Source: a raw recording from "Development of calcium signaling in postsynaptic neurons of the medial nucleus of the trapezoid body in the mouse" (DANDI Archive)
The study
The MNTB is an auditory brainstem relay of glycinergic neurons, each driven by a giant glutamatergic synapse, the calyx of Held. The authors imaged calcium in brainstem slices from mice aged one day to three weeks, spanning hearing onset at about day 12, while giving transmitter receptor agonists or trains of electrical stimuli, to ask how calcium signalling through these receptors changes with age.

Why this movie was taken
It is one of many recordings, not selected for its content and possibly uneventful. AMPA, an agonist of AMPA-type glutamate receptors, was applied to a slice from a female mouse at postnatal day 14; times and doses are not stored. Widefield fluorescence of GCaMP (brighter when calcium rises). Left: raw intensity, fixed contrast. Right: dF/F against the first 40 s, smoothed and roughly bleaching-corrected; dark grey is no change, black -6.5%, white +19.4%. There, paired light and dark edges suggest movement, slowly darkening cells may be bleaching, and bands or uniform shifts may be optical. 199 frames, about 3 s apart, 0 to 594.2 s; pixels binned 3x3; no motion correction; scale not recorded; orientation may be rotated or mirrored.

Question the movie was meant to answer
Does fluorescence in MNTB cells change during a recording with AMPA application at this age, and if so when, where and for how long?

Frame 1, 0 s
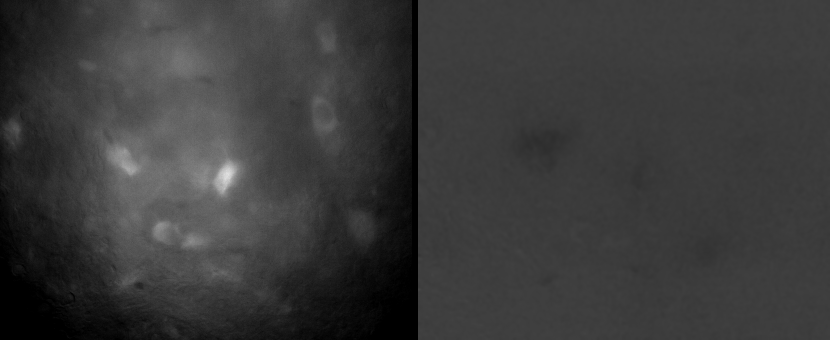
The principal neurons of the MNTB are resting in the slice, before any visible response to AMPA. Each is a round glycinergic cell that, in vivo, is driven by a calyx of Held. Glutamate from the calyx opens AMPA receptors, the cell fires, and it inhibits other auditory brainstem nuclei. Bath AMPA bypasses the calyx and acts on receptors directly. Calcium could then enter through calcium-permeable AMPA receptors or through voltage-gated channels opened by depolarization, while pumps, exchangers and buffers remove it. Other work shows that AMPA receptor subunits change around hearing onset, and at P14, two days past it, the response may differ from that of younger cells.

About ten GCaMP-positive somata stand out from hazy neuropil and out-of-focus cells. One shows a bright rim around a dim centre, as expected when GCaMP is kept out of the nucleus. Two are much brighter and more filled, which could mean more indicator, higher resting calcium or poor health; raw brightness cannot separate these. The dF/F is nearly flat. Faint dips at the two bright cells and at a diffuse patch elsewhere mean these spots start slightly below their own 40 s average, perhaps from small calcium fluctuations or focus drift.

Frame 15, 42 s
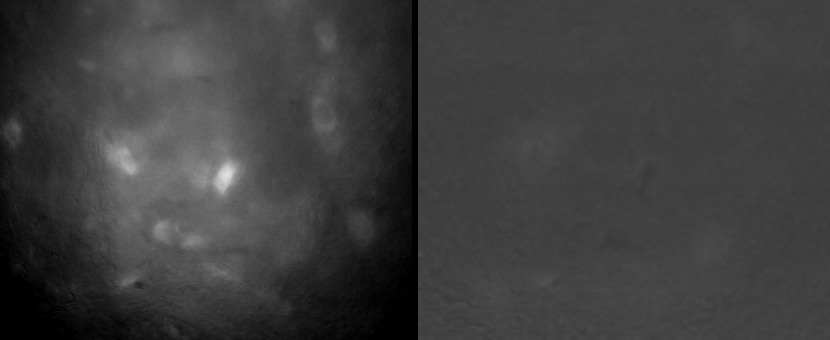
The MNTB neurons still show no clear response to AMPA: most somata stay at baseline through 42 s, including the one with the dim nucleus, with no shared calcium rise. The bright cell with haze beside it and the diffuse patch slide smoothly from slightly below their own average to slightly above it, crossing near 20 s. This steady ramp of a few percent at most does not look like firing-driven calcium transients, although sampling every 3 s could miss brief ones.

Slow drift of the tissue or focus is the likeliest cause. The brightest cell now has faint paired light and dark edges, and one of the lower pair of somata darkens slightly while other spots lighten. A slow calcium rise in the hazy cell, perhaps in an unhealthy neuron, remains possible. The darker bands across the field edges at 15 to 21 s cross cells and neuropil alike and then vanish, so they are optical rather than cellular.

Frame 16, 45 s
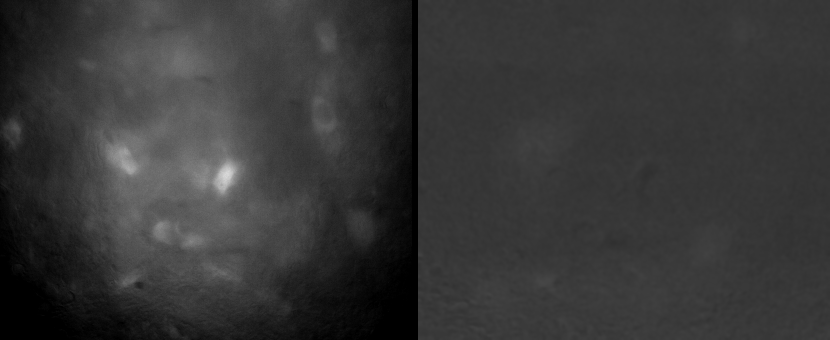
The MNTB neurons still show no calcium response to AMPA at 45 s. The whole field, somata and neuropil alike, drops by about 1% in one 3 s step, with no cell leading or standing apart. Calcium falling in every compartment at once and by the same fraction is unlikely, because cells differ in indicator, resting calcium and clearance rate. A small dip in illumination or another optical shift is more probable, and this single step cannot show whether it will last.

Against that lowered background, the haze beside one bright cell and the diffuse patch remain slightly raised, while the brightest soma keeps its faint paired edges. The slow drift described earlier therefore still fits. Either AMPA has not yet reached these cells, or any calcium entry so far is too small to detect here; the missing application time leaves both open.

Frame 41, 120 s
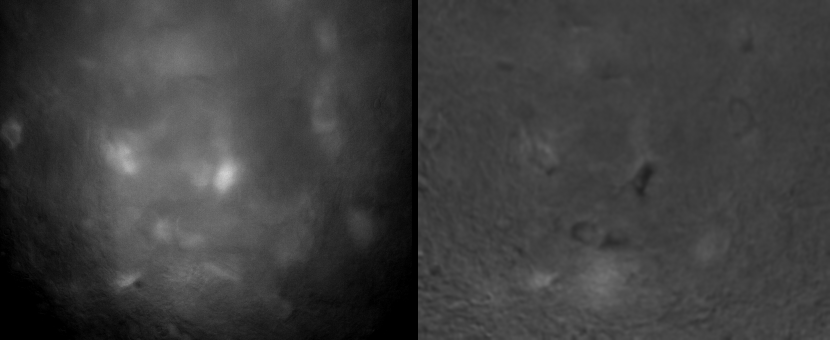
The in-focus MNTB neurons still show no shared calcium rise. Instead, the tissue is slipping out of focus: the brightest soma and the lower pair, already dimming slightly before 45 s, keep darkening to 120 s, their dF/F following cell outlines, while in the raw image the pair and the neuron with the dim nucleus lose their sharp rims. Bleaching could add to the darkening, but would not blur the edges, and fine texture at the lower margin sharpens while the centre blurs, as expected if the focal plane is shifting through a tilted slice. The field-wide dip at 45 s has gone by 57 s, supporting an optical cause.

One change has different timing. A diffuse, round patch below the lower pair is barely visible at 84 s, then clearly brightens by 96 to 108 s and levels off at about 2% above its surroundings. Its later onset, against drift already under way, makes a slow calcium rise in a deeper, out-of-focus neuron or in neuropil possible. However, it lies where the tissue is coming into focus, so a deeper cell simply growing sharper is at least as likely. A small bright cell nearby has risen gradually since the start, which fits drift better.

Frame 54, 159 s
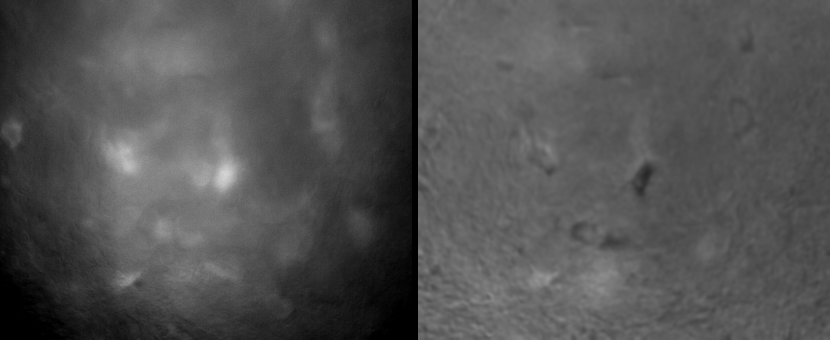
The MNTB tissue begins a broad, slow fluorescence rise that could be the start of an AMPA response. It stays near baseline through 138 s, lifts off at about 147 s along the left margin and only at about 156 s on the far side, and averages about 3% by 159 s. Unlike the single-step dip at 45 s, this is a sustained ramp, and it is uneven: stronger over the hazy upper tissue and toward the left and lower margins, weaker around the central somata.

Bath-applied AMPA would probably depolarize many neurons and processes over tens of seconds as it washes in, and widefield imaging would blend their calcium signals into haze. A rise that reaches one side seconds before the other suits drug spreading through the slice better than a change of lamp output, which should hit every region in the same frame. Other AMPA recordings from this study also show field-wide rises starting at about 150 to 200 s. Still, no in-focus soma clearly leads or exceeds its surroundings, and the brightest cell and lower pair remain dark relative to them, so drug-induced changes in light scatter or metabolic autofluorescence could contribute.

The diffuse patch below the pair had already plateaued and now stands out less, so it gives little support for an earlier AMPA response.

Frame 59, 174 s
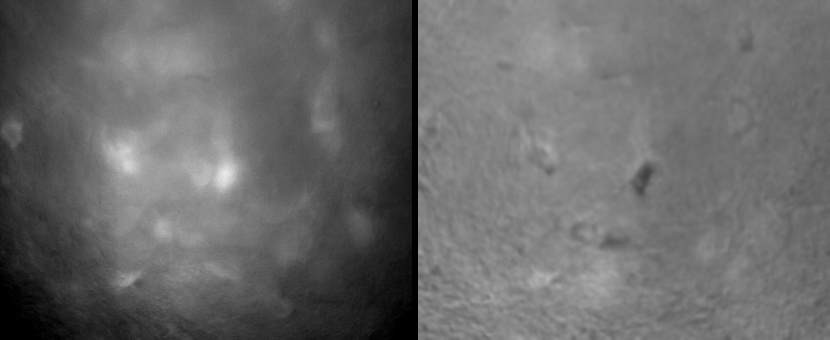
The slow, tissue-wide fluorescence rise continues without pause, doubling from about 3% at 159 s to about 6% at 174 s. It now includes the central region that lagged earlier, although the side beyond the brightest soma still trails, at about 5% against 7 to 8% in the upper left. The steady climb exceeds frame-to-frame flicker and would suit AMPA washing in and depolarizing neurons and processes throughout the slice. The spread of values and arrival times makes a simple change in illumination unlikely, though not every part of the haze need be calcium.

The first cell-specific signs are just emerging. The neuron with the dim nucleus, which had matched its surroundings, gains about 0.6% on them between 159 and 174 s, and the round member of the lower pair stops falling behind and begins to catch up from about 171 s. Two diffuse patches, one in the hazy upper tissue and one toward the lower far side, also rise about 1% above their surroundings and may be deeper neurons. The brightest soma and the pair's other member instead rise less than the tissue around them.

The paired edges barely change, so further tissue movement is not needed to explain this rise. Earlier defocus probably set the contrast, and the new rise is added on top.

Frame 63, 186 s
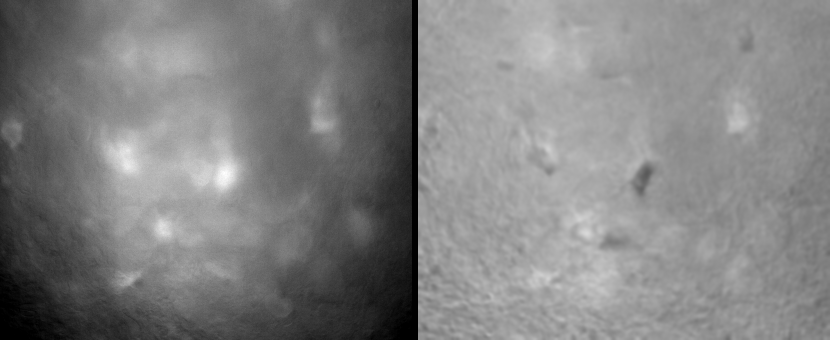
Individual MNTB cells now clearly respond: two somata break away from the tissue-wide rise, as expected if AMPA has reached them and calcium is entering faster than they clear it. One is the neuron with the dim nucleus, well to the side of the brightest soma. Its small lead at 174 s becomes obvious by 180 to 183 s, and its brightest part reaches roughly 13% at 186 s, against about 9% around it. The round member of the lower pair follows a similar course, its interior brightening within a still-dark outline left by the earlier drift. Both also brighten in the raw image without displacement, the first mostly in the cytoplasm around its still dimmer nucleus, so new movement is a poor explanation.

The acceleration could mean depolarization opening voltage-gated calcium channels, of which mouse MNTB neurons past P12 have L-, N-, P/Q- and R-types (PMC3289649), or direct entry through calcium-permeable AMPA receptors; this movie cannot separate them.

The brightest soma and the pair's other member rise less than their background. Added haze and defocus dilute their contrast, but the brightest soma may also be unhealthy: in acute neonatal cortical slices, neurons filled with GCaMP did not join evoked activity (PMC11232372).

These cell-specific rises make an AMPA response likely, even if part of the shared rise is not calcium.

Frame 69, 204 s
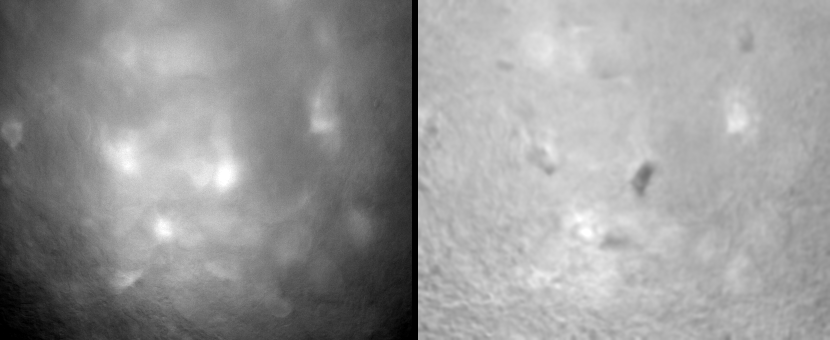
The two responding MNTB cells reach their strongest lead over the tissue and then begin to lose it, while fluorescence in the surroundings keeps climbing. The neuron with the dim nucleus gains contrast until about 192 s, then slowly gives some back even as its absolute signal still rises, its brightest part reaching about 17% against about 12% around it at 204 s. The round member of the lower pair peaks relative to its surroundings at 192 to 198 s and also eases by 204 s. A fast opening phase followed by slow decline of the cell's own excess would suit calcium entry first outrunning, then being met by, pumping and buffering, or AMPA receptors and calcium channels starting to desensitize or inactivate. Haze catching up around the cells could produce part of the same effect. Neither cell shows a return toward baseline.

The shared rise adds about 3% over 18 s, nearly as fast as before, interrupted by small field-wide dips at 189 and 195 s that look like illumination flicker. The brightest soma again rises less than its surroundings. Because it continues to rise, complete indicator saturation is a less likely reason for its weak response; overlying haze, earlier defocus or poor health remain possible.

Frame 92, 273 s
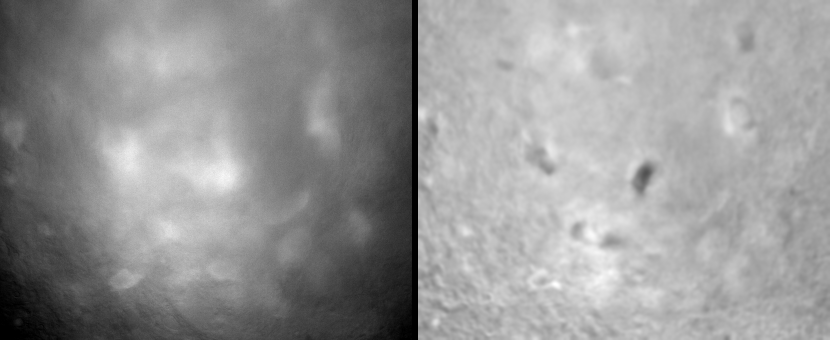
The two responding MNTB cells gradually lose their lead over the tissue. The neuron with the dim nucleus slides smoothly from about 3% above its surroundings at 204 s to about 1% at 273 s, keeping a raised rim with a dimmer centre. The round pair member fades faster: its excess is nearly gone by 216 to 228 s, then it darkens on one side and largely merges into haze in the raw image. The surrounding tissue reaches a plateau near 14% from about 213 to 246 s, with brief field-wide dips at 222 and 228 s, and slips back only about 2% by 273 s.

Faster decline in these cells than in the tissue would suit calcium clearance outpacing entry, as AMPA washes out, receptors desensitize or calcium channels inactivate. However, focus is shifting too: the brightest soma and its neighbours blur and darken, while a curved process and a lower cell's outline sharpen. That shift could exaggerate the decay, most of all in the pair member, which was already losing contrast before the response. AMPA-driven ion and water entry could be swelling the tissue, but ordinary drift, already present earlier, suffices.

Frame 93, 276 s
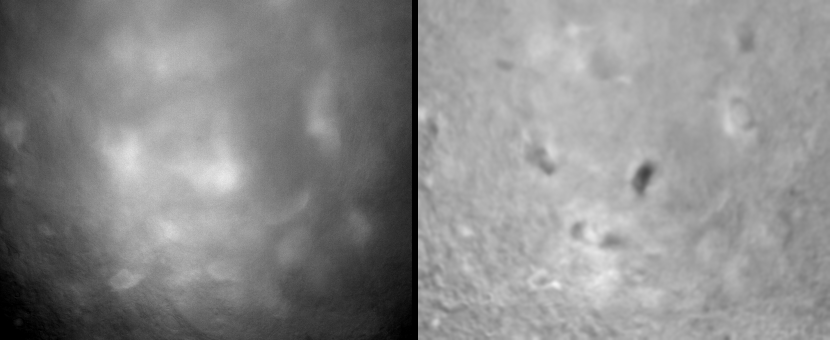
The MNTB neurons show no new calcium event over these 3 s. Fluorescence drops by about 1.4% across the whole field in one step, while the contrast between each cell and its surroundings is nearly unchanged. The brightest soma and the pair stay dark against the tissue, and the neuron with the dim nucleus keeps its raised rim and dimmer centre. Calcium clearance would not be expected to lower somata, processes and neuropil together by the same fraction, because their pumps, buffers and indicator levels differ. A brief dip in illumination, as at 45 s, is more likely, though this single step cannot show whether it will last.

The tissue remains well above its starting level, so this step is not recovery from AMPA. The fading of the two responding cells neither reverses nor clearly advances: the round pair member has lost its lead, but the dim-nucleus neuron still keeps about a third of its peak excess.

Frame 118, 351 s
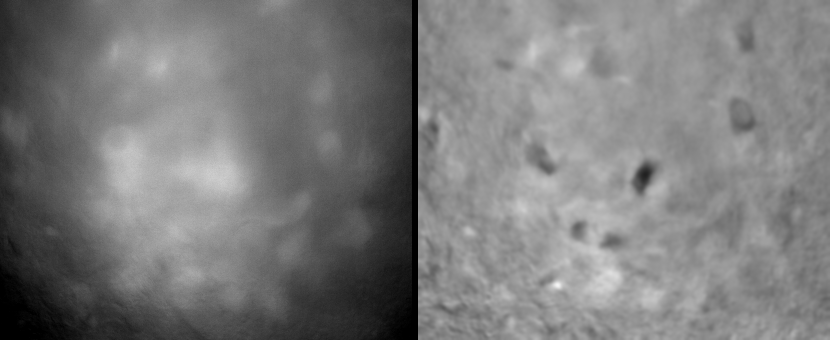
The neuron with the dim nucleus abruptly loses its remaining fluorescence. Its excess over the tissue falls slowly through 327 s, then collapses, half gone by about 339 s and nearly complete by 351 s, when the soma is darker than its surroundings in the dF/F. In the raw image the cell vanishes from between two neighbouring out-of-focus cells, one on each side and within about a cell diameter, which keep their brightness and shape. The earlier fading was therefore only a first phase.

Because those neighbours do not change, a focus shift is a poor explanation for this drop. Calcium clearance alone also fits poorly: at rest the cell stood about 3.5% brighter than its surroundings, and by 351 s only about 1% remains, so it has lost more than the AMPA-evoked signal. Loss of GCaMP through a damaged membrane after prolonged depolarization and calcium loading would explain both the speed and the depth of the fall. No membrane marker is present, so cell death is probable rather than shown.

Elsewhere the tissue declines gradually by about 2% but stays about 8% above baseline, which would suit slow AMPA washout or partial recovery. The brightest soma and the pair darken further, and the sharp lower cell blurs, consistent with continued slow defocus.

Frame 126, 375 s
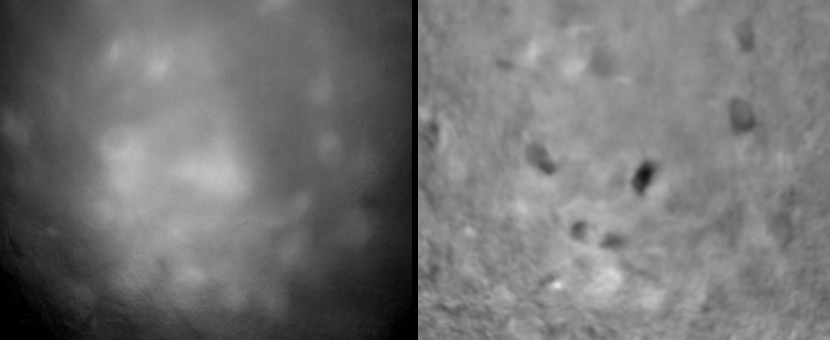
The MNTB cells enter a quiet phase, with no new calcium event from 351 to 375 s. The neuron that collapsed by 351 s loses the last of its signal by about 370 s and stays dim, without rebound. It now stands less than about 0.5% above its surroundings in the raw image, against about 3.5% at rest, so it has not simply returned to resting calcium; lost indicator, as expected of a leaky or dead cell, fits better. The brightest soma and the lower pair keep the same dark outlines, so drift has slowed. A compact bright dF/F spot below the pair also holds, but it marks a dark speck that was sharp at the start and has since blurred, not a cell with raised calcium.

Tissue fluorescence slips by only about 1%, close to the frame-to-frame flicker, and remains well above baseline in somata and neuropil alike. If AMPA caused this elevation, recovery is slow or some agonist remains. Dark cells here are dim mainly relative to this raised background, and that shared haze can hide how much of a cell's own fluorescence is missing.

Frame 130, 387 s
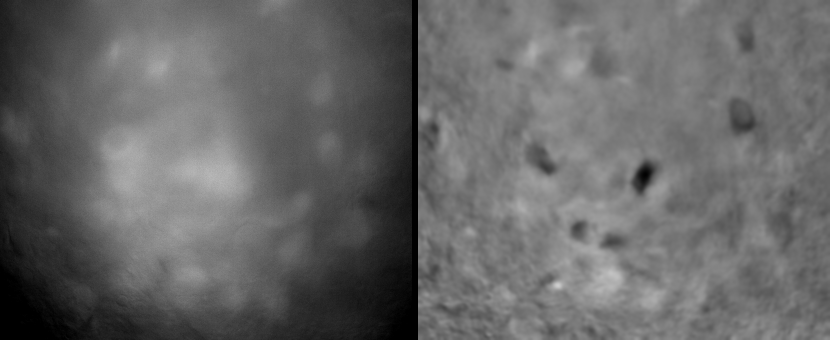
The MNTB cells stay in the same quiet state, with no cell-specific calcium event from 375 to 387 s. The cell that collapsed by 351 s shows no rebound, and the brightest soma and the lower pair keep their outlines, so neither renewed AMPA-driven entry nor further drift is evident. The round source below the pair still holds its raised signal.

The only change is a field-wide dimming of about 1 to 2%, with a drop of about 1.2% in the last 3 s step after smaller up-and-down flicker. Somata, processes and neuropil drop together with their contrast preserved, as at 45 and 276 s. Illumination flicker therefore explains it better than synchronized calcium clearance, and a single step cannot show whether it will last.

Tissue fluorescence is still several percent above its starting level. Incomplete recovery from AMPA remains possible, but so does a lasting optical offset, and this interval does not separate them.

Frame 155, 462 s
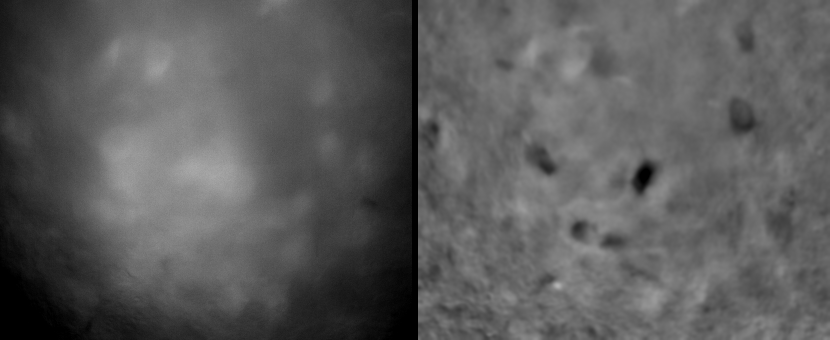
A single cell-sized source below the lower pair now loses its elevated signal. It is probably the diffuse patch that rose around 100 s, and may be a deeper MNTB neuron. It holds at about 3.6% above its surroundings through about 402 s, has lost half of that by about 420 s and most by 438 s, and is indistinguishable from the neuropil by 462 s. Its oval glow in the raw image disappears while a similar blurred cell to its side stays.

The drop resembles the earlier collapse of the neuron with the dim nucleus, but comes about 80 s later and is slower. A focus shift confined to one cell is unlikely, since the adjacent pair and the neighbouring blurred cell keep their outlines. Staggered declines could mean each cell clears calcium when its own entry stops, or loses GCaMP through a damaged membrane after prolonged depolarization. This source was hardly visible at the start, so its resting brightness cannot be used to separate these.

Surrounding tissue slips only about 1 to 2%, without another cell-specific rise, and remains about 4% above baseline. Slow recovery from AMPA or optical drift could explain this.

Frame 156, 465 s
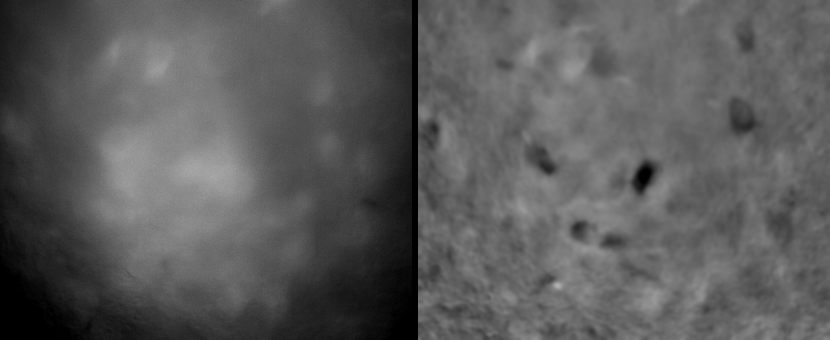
The MNTB cells stay quiet from 462 to 465 s, with no new calcium rise and no further cell-specific fall. The source below the lower pair, which had lost most of its signal by 438 s, does not rebound. The brightest soma and the pair keep their outlines and contrast, so neither renewed AMPA-driven entry nor a focus shift is evident.

Somata and neuropil together change by about 0.1%, well within the frame-to-frame flicker, so nothing in these 3 s can be read as calcium clearance.

Most of the tissue remains about 4% above its starting level. Slow or incomplete recovery from AMPA could sustain that, as could a lasting optical offset, and these 3 s do not separate them.

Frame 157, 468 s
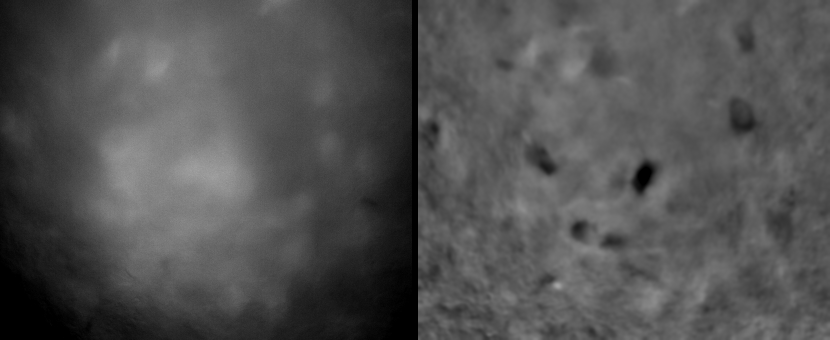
The MNTB cells remain quiet from 465 to 468 s, with no new calcium rise and no cell-specific fall. The brightest soma and the lower pair keep their outlines and contrast, and the sources that lost their signals by 351 and 438 s do not rebound. Neither renewed AMPA-driven entry nor a focus shift is evident.

Somata, processes and neuropil dim together by about 1.2% in this one step. It could belong to a slow decline as AMPA washes out, but calcium clearance should differ between cells and neuropil, and a change this uniform over 3 s better fits a small fall in illumination. Most of the tissue still sits about 3% above its starting level, so the cause of that lasting elevation, incomplete recovery or an optical offset, stays unresolved.

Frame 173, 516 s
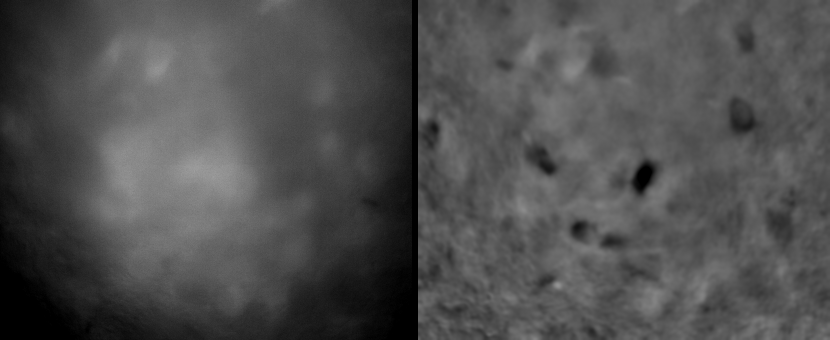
The MNTB cells remain in their quiet late state from 468 to 516 s, with no new calcium rise and no abrupt loss of signal in any soma. The sources that faded by 351 and 438 s do not rebound, and the brightest soma and the lower pair keep their outlines, so there is no sign of renewed AMPA-driven entry or a large focus shift.

The compact bright spot below the pair dims modestly relative to its surroundings. It marks a dark speck that was sharp at the start and has blurred, so its change reports focus rather than calcium. The small cell beside that speck is now darker than its surroundings in the dF/F, in line with the other defocused somata.

Somata and neuropil brighten by almost 1% by 471 to 477 s, so the drop at 468 s was mostly flicker rather than the start of faster recovery. The tissue then slips about 1% and still sits 2 to 3% above baseline, leaving incomplete AMPA recovery and an optical offset unresolved.

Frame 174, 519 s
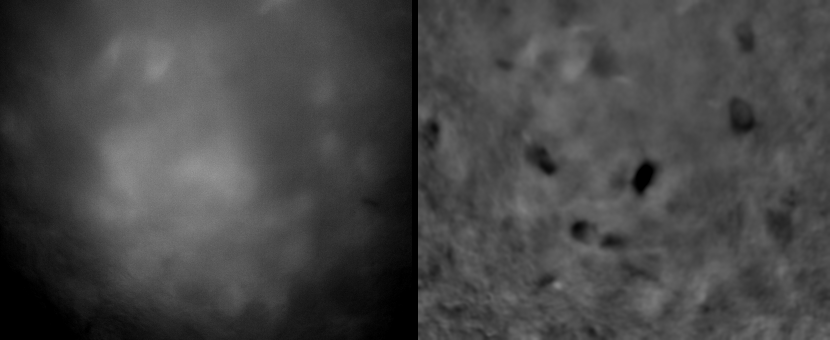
The MNTB cells stay in their quiet late state from 516 to 519 s, with no calcium rise and no loss of signal confined to one cell. The brightest soma and the lower pair keep their shapes and contrast, so neither renewed AMPA-driven entry nor tissue movement is evident. The two sources that faded by 351 and 438 s do not rebound.

Somata and neuropil dim together by about 1% in this one step. Pumps and exchangers would be unlikely to lower calcium equally in every compartment within 3 s, and similar earlier drops partly reversed, so a flicker in illumination is the likelier cause. The tissue as a whole is now only 1 to 2% above its starting level, which still fits either incomplete recovery from AMPA or a lasting optical offset.

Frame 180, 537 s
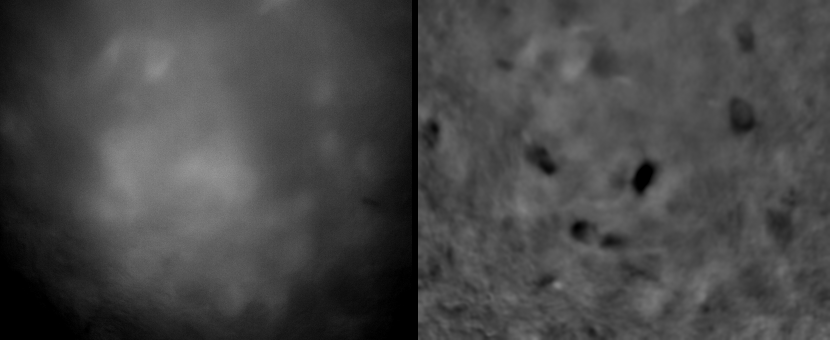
The MNTB cells stay in their quiet late state from 519 to 537 s. No soma shows a calcium rise or a loss of signal of its own, and the sources that faded by 351 and 438 s do not rebound. The brightest soma and the lower pair keep their shapes, so there is no sign of renewed AMPA-driven entry or tissue movement.

Somata and neuropil flicker together, slightly brighter at 522 s and dimmer at 525 s, and end within about 1% of where they began, at about 1.5% above baseline. Any recovery from AMPA is now too slow to separate from flicker.

Besides the brightest soma, parts of the lower pair, the collapsed neuron and a few other somata lie below their own starting level. Bleaching, defocus or lost indicator could explain this better than calcium falling below rest; for the collapsed neuron, whose neighbours kept their brightness as it vanished, lost indicator fits best.

